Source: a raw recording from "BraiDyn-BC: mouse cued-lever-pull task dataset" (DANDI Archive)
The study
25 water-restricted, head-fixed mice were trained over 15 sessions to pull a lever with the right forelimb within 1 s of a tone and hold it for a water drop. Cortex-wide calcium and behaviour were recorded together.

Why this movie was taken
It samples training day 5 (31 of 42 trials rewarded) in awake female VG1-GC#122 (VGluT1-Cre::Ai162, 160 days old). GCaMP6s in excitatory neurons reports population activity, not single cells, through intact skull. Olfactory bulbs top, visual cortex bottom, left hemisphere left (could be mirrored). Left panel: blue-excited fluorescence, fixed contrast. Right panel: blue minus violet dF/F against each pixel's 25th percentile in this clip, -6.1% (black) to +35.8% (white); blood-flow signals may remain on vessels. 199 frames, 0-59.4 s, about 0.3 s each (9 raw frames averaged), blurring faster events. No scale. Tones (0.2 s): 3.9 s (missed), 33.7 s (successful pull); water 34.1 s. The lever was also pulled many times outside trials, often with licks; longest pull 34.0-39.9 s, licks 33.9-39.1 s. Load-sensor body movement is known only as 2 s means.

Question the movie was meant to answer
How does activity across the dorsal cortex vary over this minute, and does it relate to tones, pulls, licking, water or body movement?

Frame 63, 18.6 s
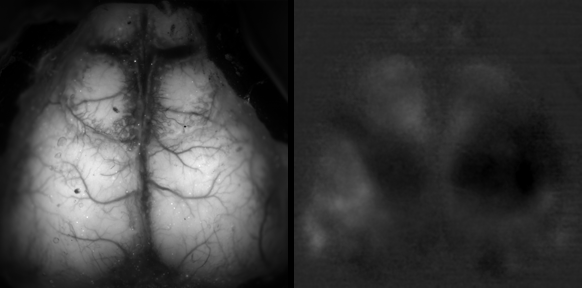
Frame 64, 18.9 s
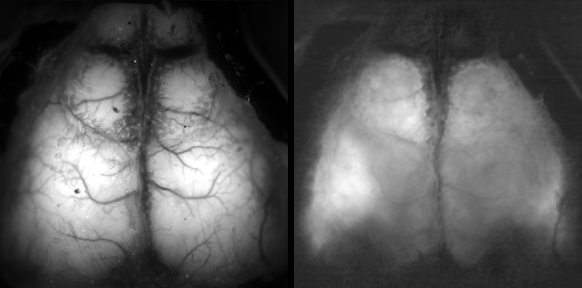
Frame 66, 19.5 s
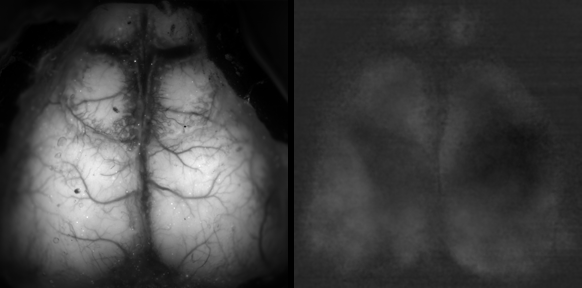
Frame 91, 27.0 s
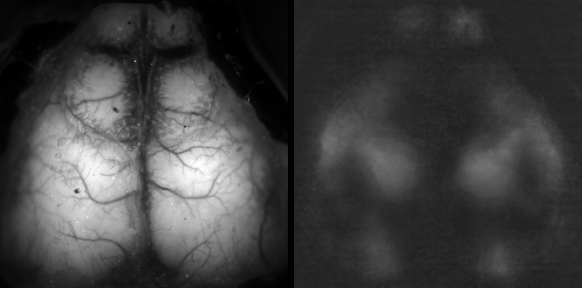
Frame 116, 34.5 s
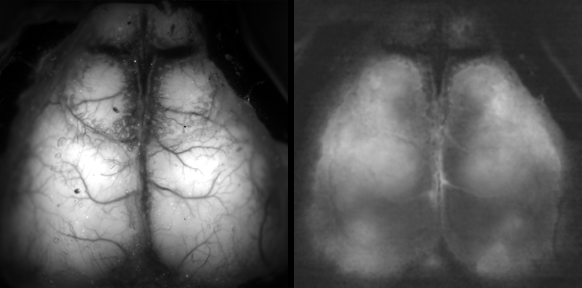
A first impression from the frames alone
The leading hemisphere of frontal-lateral bursts switches sides although the same forelimb pulls. Seen: left lateral and left frontal cortex lead at 18.6-19.2 s, the right pair at 50.1-50.7 s (beyond the displayed range), and the left again at 53.4-54.3 s. All accompany right-forelimb pulls. Known: whisker somatosensory cortex projects strongly to motor cortex of the same side. Inference: each side may have a whisker-motor loop that ignites on its own and recruits the other through the callosum, driven by one-sided whisking or touch rather than by the pulling limb.

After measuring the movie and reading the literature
Cortical bursts favour either side, not clearly earlier
In one mouse, 5 of 8 brief, very strong bursts over the side and front of the cortex were clearly stronger on one side (3 left, 2 right), but no side was shown to start first, the bursts did not follow lever pulls more often than chance, and the cause is untested.

What fails comes first. The reader's 'leading' side is a stronger side; an earlier start is not shown. Half-rise times differ by at most 0.04 s at the named events, and a synthetic control shows that 0.2 s would be seen but under 0.1 s might not. Twice the stronger side rose slightly later. Nor are the bursts tied to pulling beyond chance: 6 of 8 fall near pulls against 4.2 expected, p=0.18, and a right-biased burst at 2.4 s has no pull within 3 s. The whisker-motor loop and callosal mechanism are untested: the clip carries no whisker data, and the source filmed only the right face.

What stands is a side bias that reverses. Of 8 large brief bursts, 3 favour the left, 2 the right and 3 neither. The left cases are strong: lateral cortex 29.8 vs 15.1% at 18.9 s and 32.9 vs 14.5% at 53.7 s. The right case at 50.4 s (22.6 vs 30.7%, clipped) is about 2 SD of ongoing left-right fluctuation. Frontal cortex shares the sign in 7 of 8. The blue channel alone agrees, and ROI or midline changes do not reverse it. Image shift is below 0.2 px, although it correlates with the index at r=-0.44.

In the same mouse on day 8, again 5 of 8 bursts are asymmetric, 3 left and 2 right. Day 10 had two, near symmetric; another mouse had three symmetric ones; two mice had none. Lateral and frontal side differences covary in all six movies and four mice, with or without bursts: ordinary same-side sensory-motor coupling predicts this.

Why this mouse has so many large bursts is open. Aberrant GCaMP-line events look similar in size, rate and place, but are nearly always symmetric in print, the source reports none, and these burst maps vary (median r 0.71 and 0.44). I give that 40%, and ordinary one-sided face or body movement 40%.

Could the processing produce it? Averaging nine frames hides short lags and widens events but cannot reverse a spatial bias. Display clipping lowers the right value at 50.4 s and floors some dark pre-burst frames, affecting amplitudes but not the unclipped-floor blue check. The per-clip baseline shifts size, not the reversal. One minute per session cannot give rates for the animal.

Decisive test: 30 Hz data over all this mouse's sessions, measuring burst width, side and delay against right-face and forepaw tracking.

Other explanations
1) Ordinary movement or arousal bursts with one-sided face, whisker or body movement: about 40%. For: variable maps, same-side lateral-frontal coupling in all mice, crossed whisker input, asymmetric whisker positioning known in head-fixed mice (abstract). Against: size and number unusual in this mouse; pull timing not beyond chance. No whisker data, so untested. 2) Independent whisker-motor loops recruiting the other side through the callosum: about 10%. Delay unresolved; callosal activity is reported lower during whisking, which does not favour it if the mouse was whisking. 3) Pull kinematics: about 5%. Left bias followed pull duration in this movie (rho=0.76, p=0.03, n=8, post hoc) but not on day 8 (rho=0.02, n=10) or pooled (0.33, p=0.18). Mean L-R at pulls: 2.4 against null 0.6 sd 1.3; no clear side preference in any of 6 movies. 4) Blood flow, motion, gain, saturation or midline: under 5%; fixed gain cannot reverse sign, blue-only agrees, sub-pixel shift; the dx correlation is the one point for it.

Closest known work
Nearest opened: PMC5604087, Steinmetz 2017. Same: large, brief, recurring events, largest in antero-lateral somatosensory, motor and frontal cortex. Differs: other reporters (Ai93, Ai94; Ai162 not found in the passages read), events nearly always symmetric. Left as new, if confirmed: dominance that switches side between events in a VGluT1-Cre::Ai162 mouse (10 of 16 bursts beyond +/-0.1 over two sessions). PMC8253780 (opened in passages): callosal activity and interhemispheric correlation of barrel cortices fall with whisking; electrodes and axon imaging, no side-switching bursts. PMC6086870 (opened in passages): one-sided air puff gives contralateral then, about 8 ms later under sedation, ipsilateral response; evoked averages. PMC9426778: abstract only. PMC12307678: source, opened in passages. PMC6891063 (Dominiak 2019, cited by the source): could not be opened.

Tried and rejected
Temporal lead (control). Pull locking by circular shift: p=0.18 and 0.28. Pull duration as driver: fails on day 8. Contralateral bias at pulls: none clear. Motion, duplicated frames, saturation, ROI and midline placement. My first draft said the brief large bursts were absent from all three other mice; the whole-dorsal measure suggested that, but the sensorimotor measure finds 3 in one of them, so it is narrowed. Lateral-frontal sign agreement on day 8 is only 4 of 8 bursts (4 of 5 asymmetric ones). AI of weak events not interpreted (small denominators); movie 16131079 at 25.5 s has an invalid frontal AI. A check text was cut off for later movie 16131079 and all 16130693 events; its traces were used. A check was a syntax error. Frame-rate lick, face and pupil data unavailable.

